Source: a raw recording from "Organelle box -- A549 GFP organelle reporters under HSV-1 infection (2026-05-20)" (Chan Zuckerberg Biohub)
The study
Live A549 human lung adenocarcinoma cells, each well carrying one GFP-tagged organelle marker, were left uninfected or infected with mCherry-tagged herpes simplex virus 1 (HSV-1) at MOI 3 and imaged on a spinning-disk confocal.

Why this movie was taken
It is one field of an organelle-reporter collection, not chosen for what it shows. This is infected well B4 (16 fields with this marker; 9 uninfected control fields come from well A4). Top left: GFP-VPS35, a retromer/endosome marker, shown as a maximum projection that may not span the cells' whole depth. Top right: label-free phase, one plane. Bottom left: the virus's mCherry, which fills infected cells, one plane. Bottom right: Hoechst (DNA), one plane. There are 8 frames, at 0, 3, 6, 9, 12, 15, 18 and 21 h after virus was added; 0.349 µm per pixel. Fluorescence is displayed at gamma 0.7 with fixed contrast, and the brightest parts can saturate. Bleaching, drift and focus are not corrected. Cells can move, divide or detach unseen between frames, and fields of one well may overlap.

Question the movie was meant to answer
Do the VPS35 signal, the viral mCherry signal, the nuclei and cell shape change over 21 h after virus is added, and if so when and in which cells?

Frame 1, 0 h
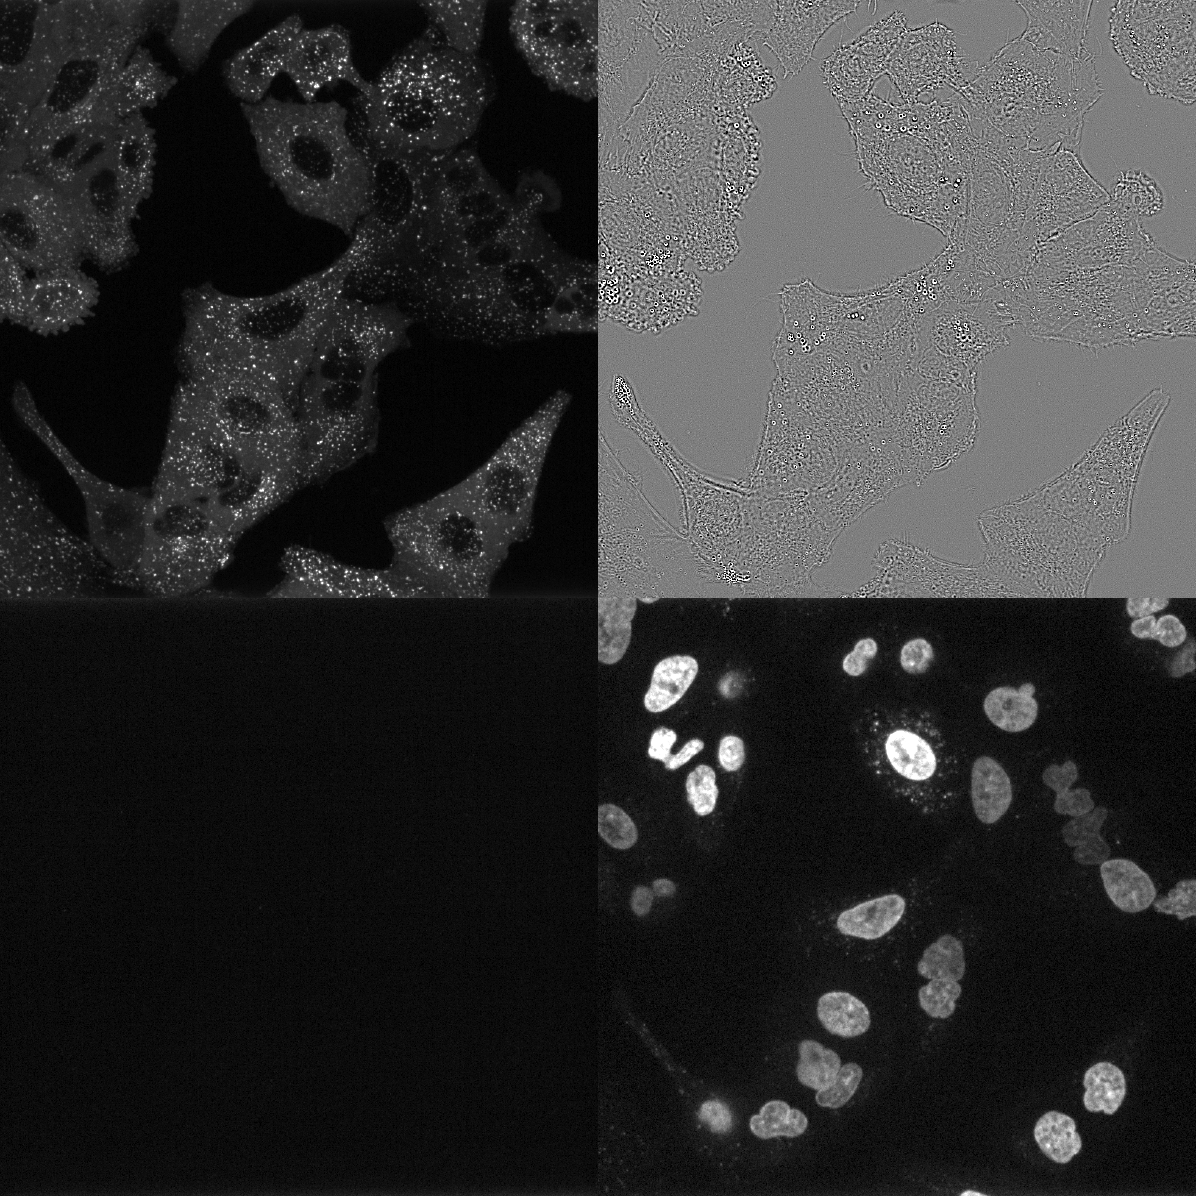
These A549 lung epithelial cells are still running normal endosomal sorting, with no sign yet of viral gene expression. VPS35 is the core scaffold of retromer, which cycles between the cytosol and endosome membranes, where it gathers cargo receptors into tubules bound for the Golgi or the plasma membrane. Both pools are visible here: GFP-VPS35 marks hundreds of discrete puncta, probably endosomes, spread through each cell over a diffuse cytosolic haze, and it is largely excluded from nuclei. Puncta density and brightness differ between cells, so each cell is best compared with itself later.

HSV-1 delivers its DNA to the nucleus, replicates there, and then uses cytoplasmic membranes for final envelopment, so the experiment asks whether infection disturbs retromer-bearing endosomes as the cell is taken over. Viral mCherry is absent at 0 h, as expected before new viral protein accumulates; this does not show which cells virus has reached.

Most cells are flat, spread and joined in islands. Hoechst shows nuclei with textured chromatin, but many are already lobed or clustered in several pieces, and one bright nucleus is ringed by cytoplasmic Hoechst specks. A small rounded body sits at one island's edge. These irregularities precede any viral effect and must not be credited to infection later.

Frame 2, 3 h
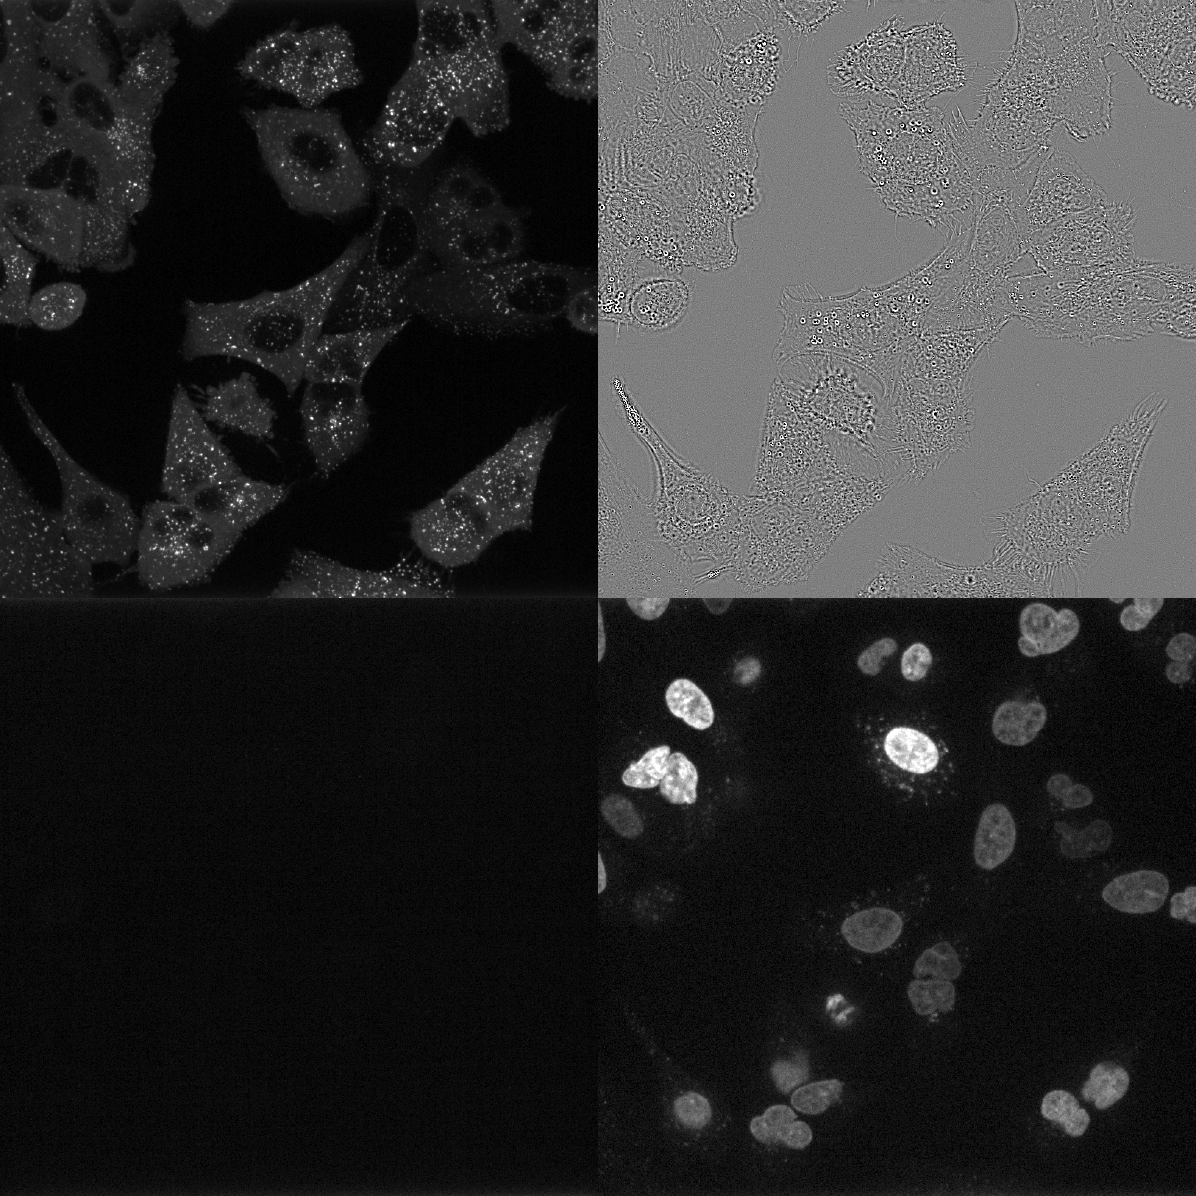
Many cells have pulled in their edges over these three hours, before any viral mCherry is detectable. In the central island VPS35-filled cytoplasm has separated between neighbours, and several margins, including those of the two-nucleus lower-right cell, now carry fine spikes that are probably retraction fibres still anchored to the substrate. The area covered by cells has fallen about 15%, and two other fields of this well lost 13–25%, while three uninfected fields gained 5–16%. Ordinary migration or imaging stress is therefore a poor explanation; an early effect of virus fits better, though other differences between the two wells remain possible. Absent mCherry does not rule out entry or early viral transcription.

Retromer still sits on discrete endosomes, though many cells show fewer puncta, with the remainder often coarser or nearer the nucleus. Endosome clustering or coalescence fits, but focus could also remove faint puncta.

One central-island cell has shrunk to a ragged patch, and its formerly oval nucleus is now short, condensed bars without a clear VPS35-excluded nucleus. Mitosis or early death could explain this. Another cell, beside the left island, has rounded up smoothly, its DNA reduced to faint specks in this plane.

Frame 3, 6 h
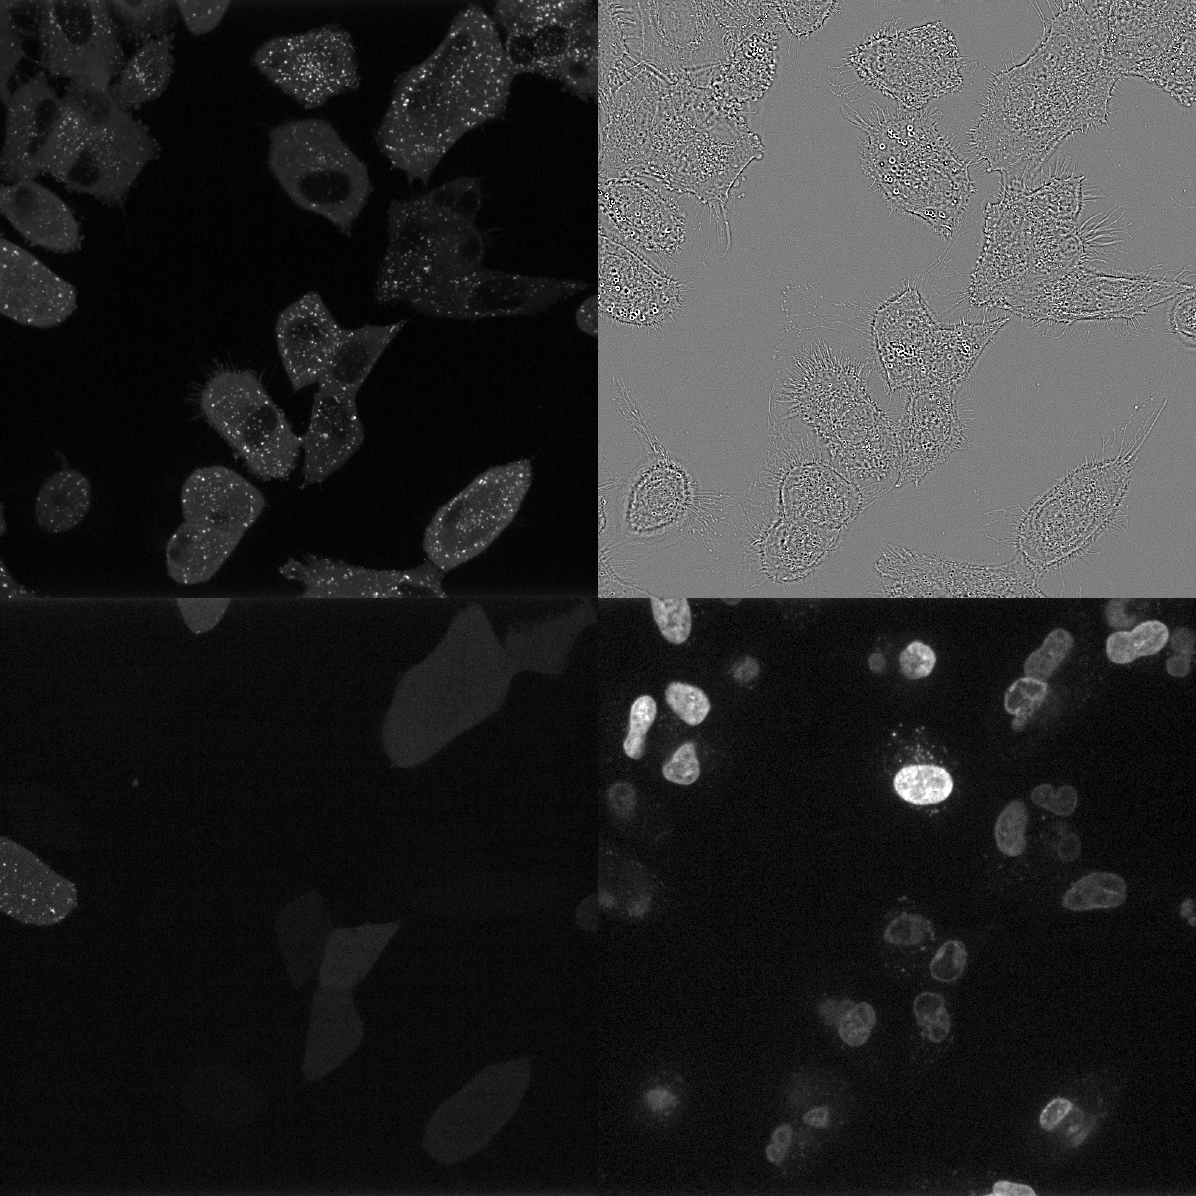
Infection becomes visible: viral mCherry first appears between 3 and 6 h, in only some cells, so viral gene expression is starting asynchronously. It fills the large upper-right cell and its neighbour, the central trio, the lower-right cell and, most strongly and with puncta, a left-edge cell; the lower cluster and right-centre group are barely above background. Elsewhere it is undetectable, which may mean delay rather than escape.

In several positive cells, including two of the central trio and the lower-right cell, Hoechst now outlines the nuclear rim around a darker interior. In other HSV-1 work, expanding viral replication compartments push host chromatin outward [PMC6832731]; that probably explains this, though replication is not labelled here.

Cells keep shrinking and separating, leaving long retraction fibres, but mCherry-negative cells such as the formerly tailed lower-left one do so too. Contraction therefore does not require detectable mCherry. VPS35 puncta persist in positive cells, so retromer has not broadly left endosomes.

The central-island cell with condensed DNA at 3 h seems to have survived: its neighbours' nuclei can all be accounted for, and in its place sits a spike-fringed, mCherry-negative cell with a re-formed, two-lobed nucleus. Leaving mitosis without visible division would fit; early death would not.

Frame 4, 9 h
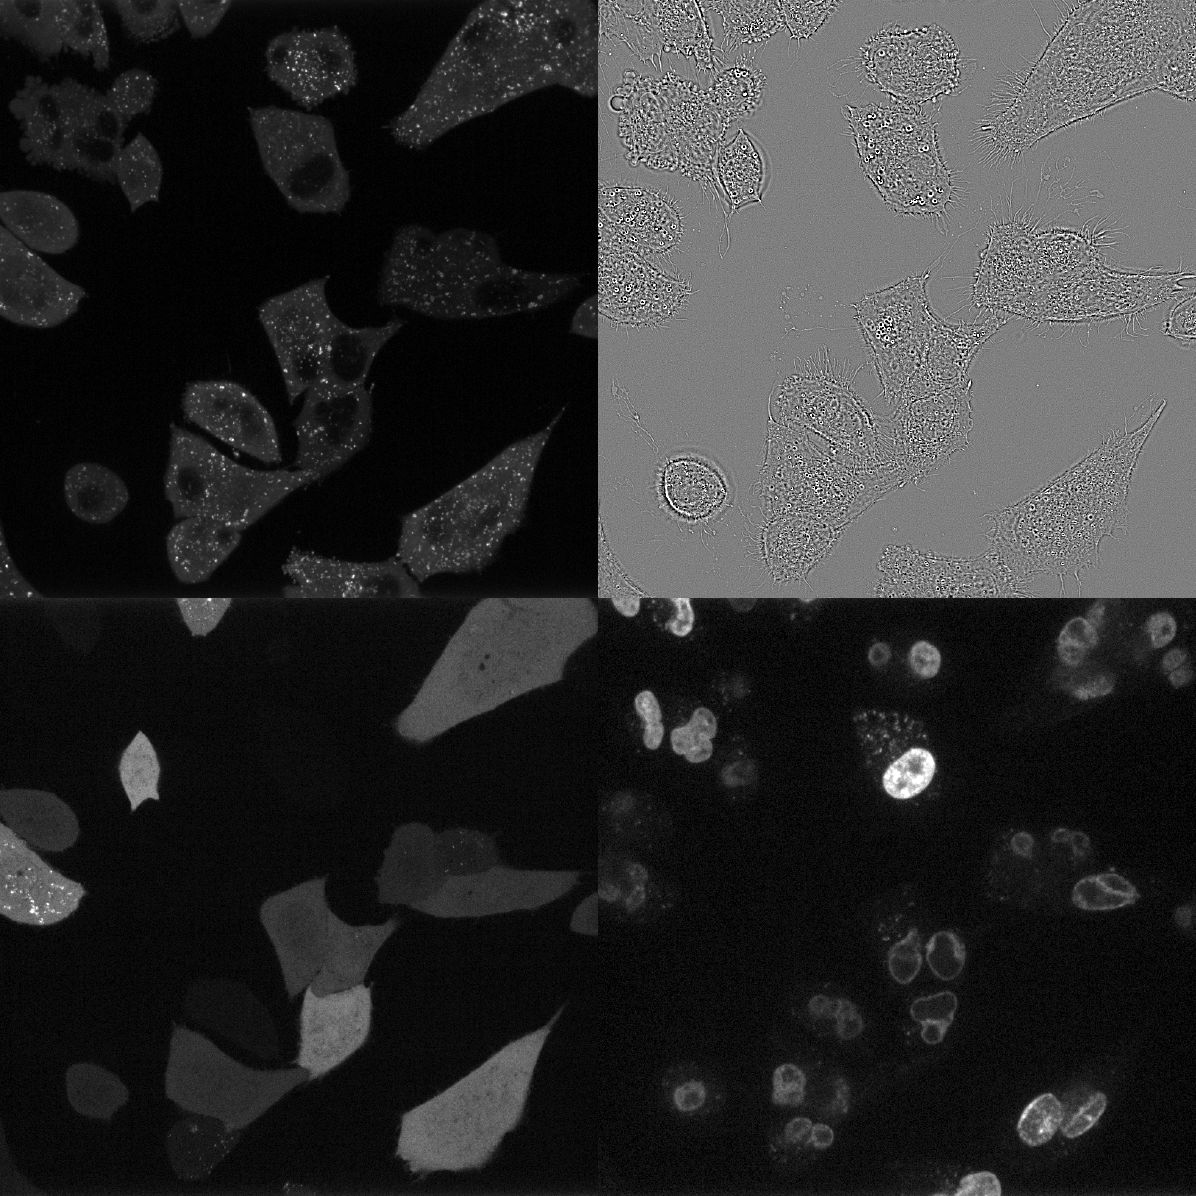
Viral gene expression is now accelerating and reaching more cells. Every clearly positive cell from 6 h carries more mCherry, most steeply the lower cell of the central trio and the lower-right cell. The right-centre group and lower cluster, barely above background at 6 h, and the rounded lower-left cell, then negative, are now weakly positive. A small spindle cell beside the upper-left island went from undetectable to among the brightest, so cells differ in rate as well as onset. The upper-middle pair and most of that island remain near zero.

Chromatin mostly follows this split: nuclei in many positive cells, including the whole trio, are now hollow Hoechst rims, while most mCherry-negative cells keep filled, textured nuclei. One small, dim nucleus at the upper-middle site already looks ring-like without detectable mCherry. The overall match strengthens the idea that viral replication compartments are displacing host chromatin.

Contraction is reversible in some cells: the trio and the lower-right cell have re-spread despite rising mCherry, whereas the mCherry-poor upper-left island has drawn in, its edges covered in rounded blebs. VPS35 puncta persist in strongly positive cells, so retromer remains on endosomes there.

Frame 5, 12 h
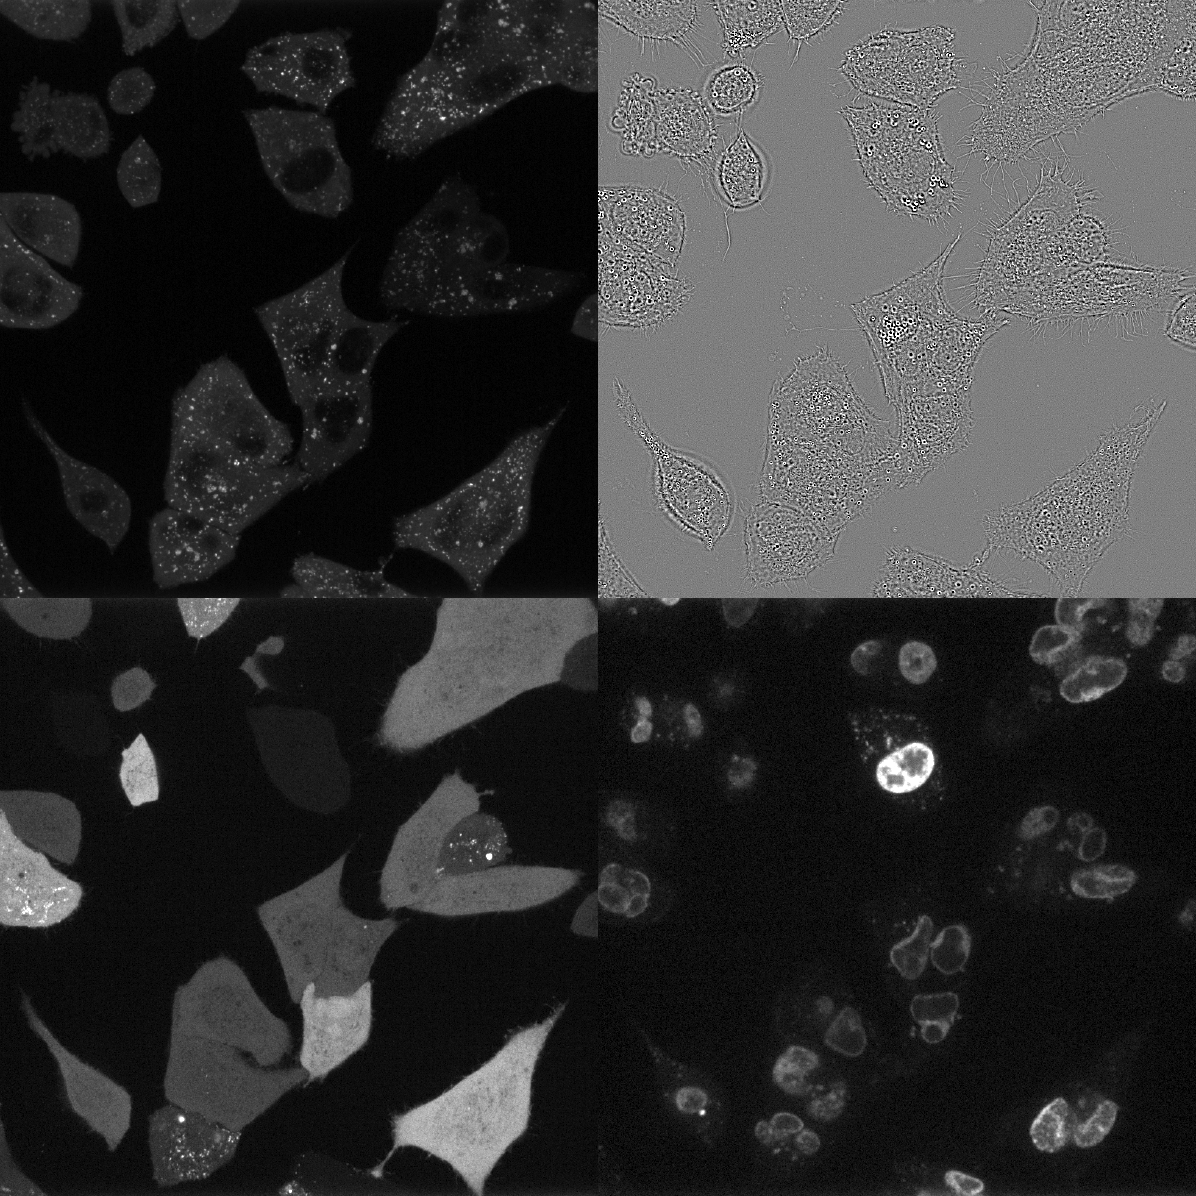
Viral gene expression now reaches much of the former low-mCherry group. The rounded cell of the upper-left island turns on clearly, the lower upper-middle cell faintly, and above it mCherry appears for the first time as patches along one edge of a still-negative cell, probably a second, overlapping cell switching on. The blebbing island remnant stays near zero. The faintly positive upper-middle cell's bright, textured nucleus now has large dark voids edged by chromatin, so marginalization accompanies weak mCherry, consistent with expanding replication compartments.

In the lower cluster, the upper cell, the one with condensed DNA at 3 h, has caught up with its neighbour as the gap between them largely closes. Independent accumulation could explain this; so could fusion, although a faint boundary persists. Bright mCherry puncta have grown in the oval right-centre cell and the bottom cluster cell despite modest diffuse signal. They may be viral assemblies or vesicles.

VPS35 puncta keep a similar average size in the trio and lower cluster, about 2 µm², so endosomes are not swelling generally, though a few large clumps stand out in the lower cluster and right-centre group. Retromer is still on membranes. The rounded lower-left cell has re-spread into a long spindle as its mCherry rises, so rounding was reversible there.

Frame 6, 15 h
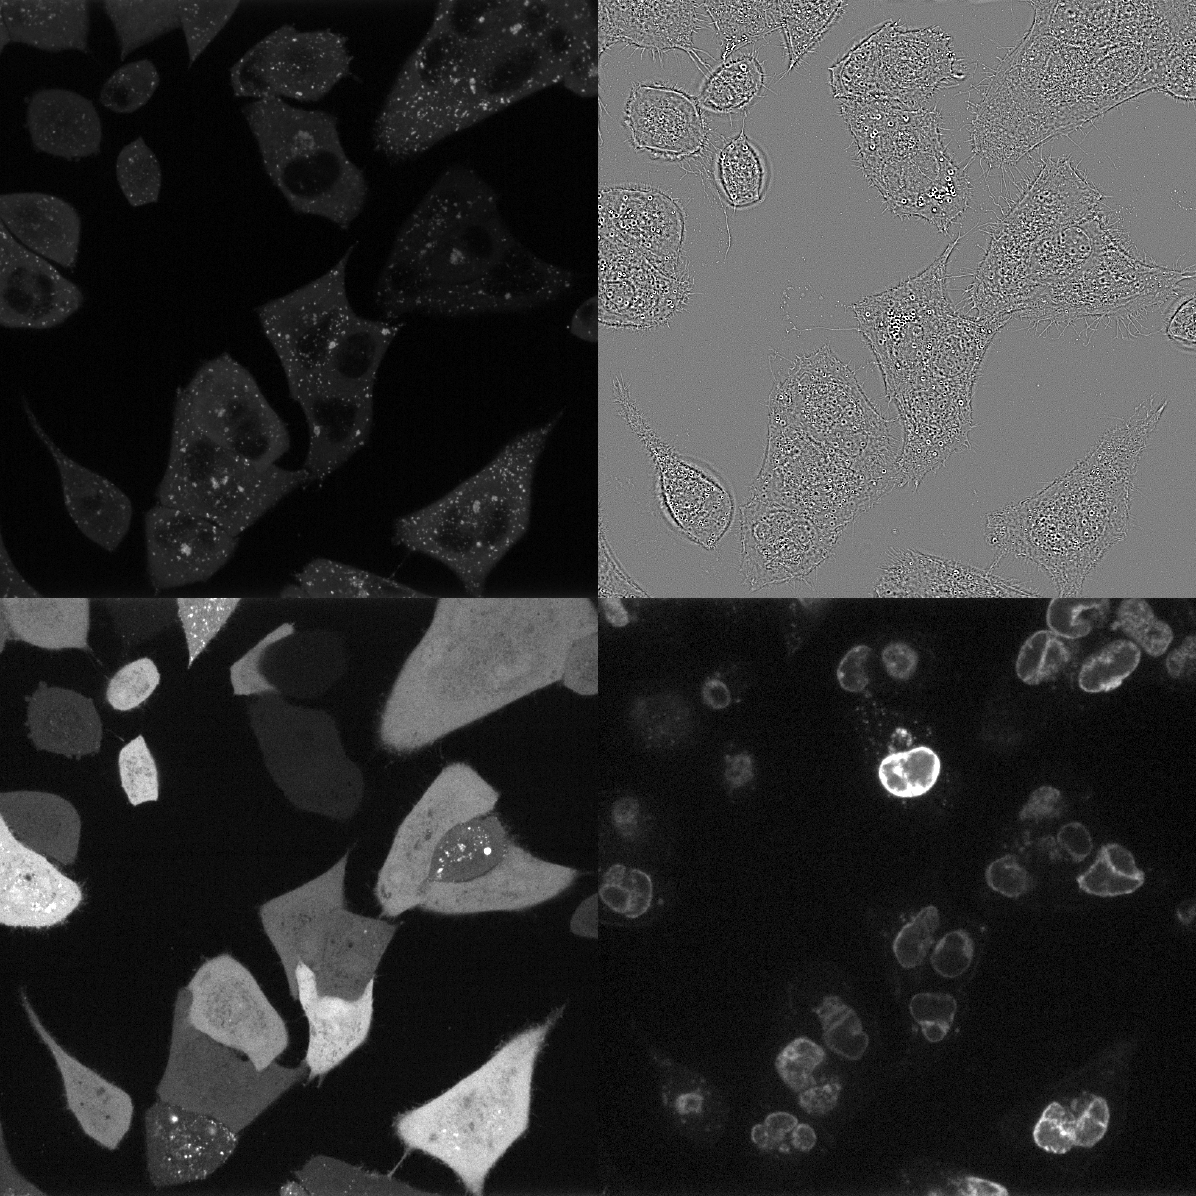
Viral gene expression is still climbing at each cell's own pace. The upper cell of the lower cluster now carries far more mCherry than its neighbour across a sharp border, which argues against the fusion I raised at 12 h. The rounded upper-left cell has become one of the brightest, and the patches in the upper-middle group have filled out into a wedge-shaped cell beside an almost negative neighbour. The blebbing island remnant has become a compact, rounded body that is now weakly positive.

mCherry level and nuclear change remain uncoupled: the lower upper-middle cell has gained little mCherry, yet its nucleus is now mostly void, with bright chromatin pressed to the rim and into a septum. Replication compartments probably continue to expand there.

Retromer remains membrane-bound. VPS35 puncta gather into clumps beside nuclei in that cell, the right-centre group and the lower cluster, perhaps through endosome clustering. In the low-mCherry cell many of the cytoplasmic Hoechst specks have drawn into a clump of the same place and shape as the VPS35 one. The Hoechst-bright nucleus is dark for VPS35, so signal leak is unlikely; the specks are probably in, or packed among, the clustered endosomes. The trio's puncta are no larger than at 12 h.

